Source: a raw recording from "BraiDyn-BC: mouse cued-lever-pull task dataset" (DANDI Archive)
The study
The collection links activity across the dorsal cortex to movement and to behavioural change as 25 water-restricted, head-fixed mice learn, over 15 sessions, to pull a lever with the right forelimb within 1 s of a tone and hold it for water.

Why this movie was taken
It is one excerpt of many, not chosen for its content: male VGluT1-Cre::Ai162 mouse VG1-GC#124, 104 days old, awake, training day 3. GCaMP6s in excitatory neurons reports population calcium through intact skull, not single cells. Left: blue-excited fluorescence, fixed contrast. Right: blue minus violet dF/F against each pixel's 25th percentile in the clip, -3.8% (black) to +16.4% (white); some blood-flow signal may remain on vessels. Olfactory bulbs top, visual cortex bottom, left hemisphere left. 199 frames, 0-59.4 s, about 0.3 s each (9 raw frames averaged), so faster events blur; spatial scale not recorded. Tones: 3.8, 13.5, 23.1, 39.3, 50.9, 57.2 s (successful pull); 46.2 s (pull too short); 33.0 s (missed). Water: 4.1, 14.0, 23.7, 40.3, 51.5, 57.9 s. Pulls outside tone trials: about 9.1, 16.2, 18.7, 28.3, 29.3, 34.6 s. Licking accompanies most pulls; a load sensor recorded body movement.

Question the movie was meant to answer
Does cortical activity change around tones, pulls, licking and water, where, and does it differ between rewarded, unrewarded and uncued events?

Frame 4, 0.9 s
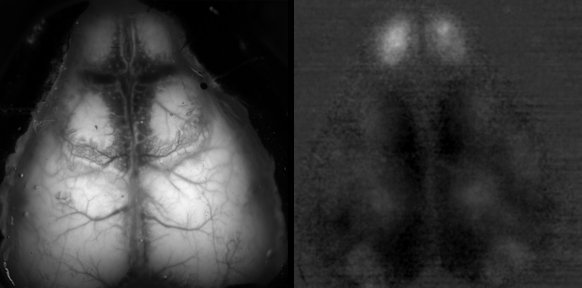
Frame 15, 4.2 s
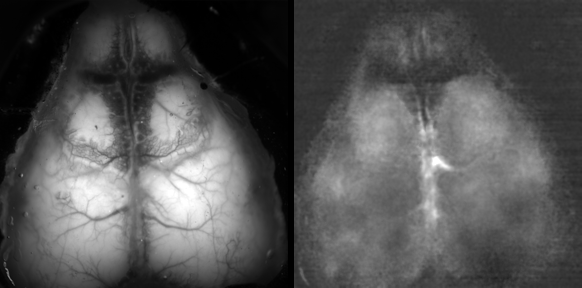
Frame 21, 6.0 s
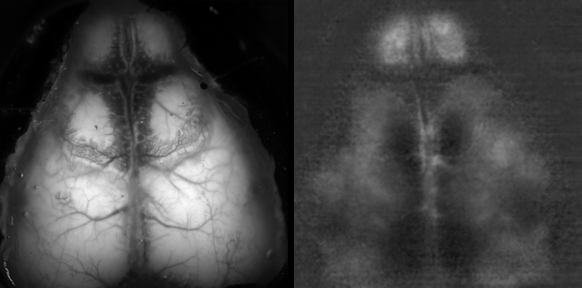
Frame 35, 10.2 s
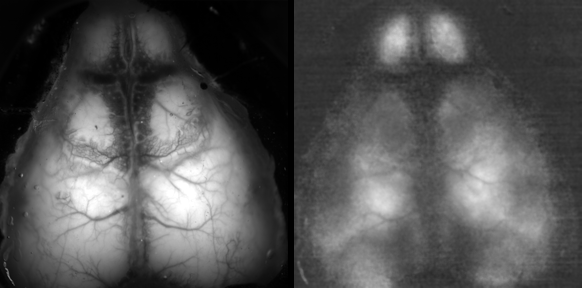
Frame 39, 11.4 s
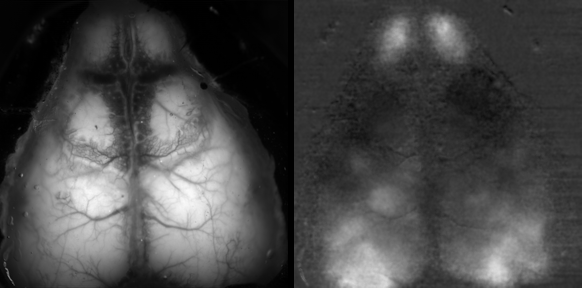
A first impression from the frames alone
Olfactory bulbs and midline cortex sit in opposite states whenever the brain is not broadly active. Frames: when the midline strips stand out above lateral sensorimotor cortex, the bulbs are below or near reference (3.3, 13.5, 18.6, 21.9, 32.1, 39.0 s). When midline cortex is darkest, the bulbs are bright (0.9, 6.6, 20.1, 48.0 s). The opposition disappears in broad movement-linked activation, when both rise (15.0, 40.5 s), and in shutdowns (45.6 s). The notes treat bulb dips mainly as a pre-tone feature, but one also comes with the uncued 18.6 s midline state, so brain state fits better than tone expectation. Established: bulb output neurons follow sniffing. Inference: slow or shallow breathing in a quiet, inward state may lower bulb drive while a midline network rises, with active sniffing doing the reverse.

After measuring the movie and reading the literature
Olfactory bulb trails midline cortex around movement bouts
In most licking or lever-pulling bouts of four mice (48 of 54 bouts), the olfactory bulbs brightened after midline cortex did, typically by 0.3 to 1.3 seconds, so single frames can look like two opposite brain states.

Not testable first: breathing. The first reader's mechanism (shallow breathing in a quiet inward state) needs a respiration trace, and none was available. The test of a general opposition outside movement came out mostly against it.

The frames themselves were read correctly. The bulbs are dark while medial frontal and retrosplenial strips are raised at about 3, 13.5, 18.6, 22, 32 and 39 s, and bright when the midline is darkest at 0.9, 6.6, 20 and 48 s. But as a rule about brain states this does not hold. Bulb and midline are nearly uncorrelated at the same instant (+0.10), only weakly negative away from licks and pulls (-0.26, p 0.16), and positive in four of five other movies. Within this clip, quiet stretches split four negative and four positive. The strong opposition appears only when the midline is judged against lateral cortex, which itself moves with the bulb.

Order in time explains most of it. The bulb reached half height after the midline in 48 of 54 bouts, across six movies and four mice, by at least one frame in 45; six bouts went the other way and one mouse shows only a one-frame delay. The bout-averaged midline starts before the first lick or pull in all six movies. A frame before a bout thus pairs raised midline with low bulb; one after it pairs fallen midline with a bulb still fading. A delayed somatomotor trace, containing no bulb data, produces as strong a false opposition.

The lag does not explain everything. In this clip's quiet frames the correlation is negative across lags, reaching -0.57 (p about 0.05), and part remains after allowing for delayed lateral cortex (-0.15 to -0.35). A brief real opposition in this mouse is therefore possible, but unproven.

Could processing create this? The 0.3 s averaging hides shorter delays and blurs onsets but cannot produce a one-second lag. The percentile baseline and damping of dim pixels rescale the bulb without shifting it in time; the dark look of the bulb is partly set by that baseline. Violet subtraction is not the source: blue alone and violet regression both keep the lag in six of six movies. Excerpting matters: each clip is one minute, with 11 to 117 quiet frames. In rec_16131026 the bulb signal largely matches the implied violet trace and is unreliable.

The nearest opened paper is the dataset's own, PMC12307678, which groups bulb with a retrosplenial area as pupil-like. PMC3610170 shows whole-bulb brightening with sniff bursts in clean air. What is left as new is only the counted delay; its cause is inference.

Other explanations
A. Brief genuine midline-up/bulb-down state between bouts (about 15%). For: main quiet r -0.57 near lag 0 (p about 0.05, best of 7 lags), residual quiet partial -0.15 to -0.35, two clear stretches. Against: 4 of 8 quiet stretches in the same clip positive; 4 of 5 other movies positive. The breathing mechanism was not testable.
B. Blood or motion (about 7% as main cause). Against: implied violet OB SD 0.57% against 3.87%; blue-only quiet r is the same sign (-0.32); lag survives blue-only and violet regression. For: midline vessels flash at bout onset; implied violet OB also correlates with midline (main r 0.58 at 0.3 s); in rec_16131026 implied violet OB matches the corrected OB (r 0.96), so its bulb signal is not trustworthy.
C. Pre-tone expectation lowers bulbs (about 3%). A dip also precedes the uncued 18.7 s bout, so a tone is not required; the first reader was right on this.
D. Built-in index effect (contributes): judging midline against lateral cortex imports the OB-somatomotor correlation.

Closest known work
Nearest: PMC12307678 (opened), the same dataset. Same: pull-locked OB activity with a pupil-like time course. Left as new: only the delay of OB behind midline, counted per bout; it also disagrees somewhat with grouping OB and RSPagl as alike.
PMC3610170 (opened): mitral/tufted GCaMP2 in awake mice; rapid sniffing raises fluorescence over the whole bulb even in clean air. Same: bulb-wide brightening. Differs: no cortex, no task bouts.
PMC7378796 (opened in part): bulb neurons lock to the sniff cycle in awake mice. Differs: single-cycle scale, no cortex.
PMC5883328 (opened in part): running and arousal affect cortical areas with region-specific temporal filters. Differs: voltage imaging; no bulb in passages read.
PMC13313688, PMC10120783 (abstracts only, not opened): early retrosplenial activity in a whisker task; M2 in self-initiated locomotion. No bulb.

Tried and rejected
Same-time partial correlations (-0.53 to -0.61; -0.56) rejected as evidence, since a delayed non-bulb trace reproduces them. My earlier statement that conditioning on lagged somatomotor cortex 'removes' the opposition in all six movies is withdrawn: it used a filter fitted on half of each clip, and fixed filters leave a residual in main and rec_16130789. Removing bout-locked averages leaves same-time r at +0.06 to +0.74, never negative. Load sensor, 2 s bins: midline follows in the same bin and reverses in the next in 4 of 6 movies; OB stays positive in both bins in 6 of 6; consistent with lag but coarse. Not runnable: breathing, pupil, raw 30 Hz data, whole sessions.

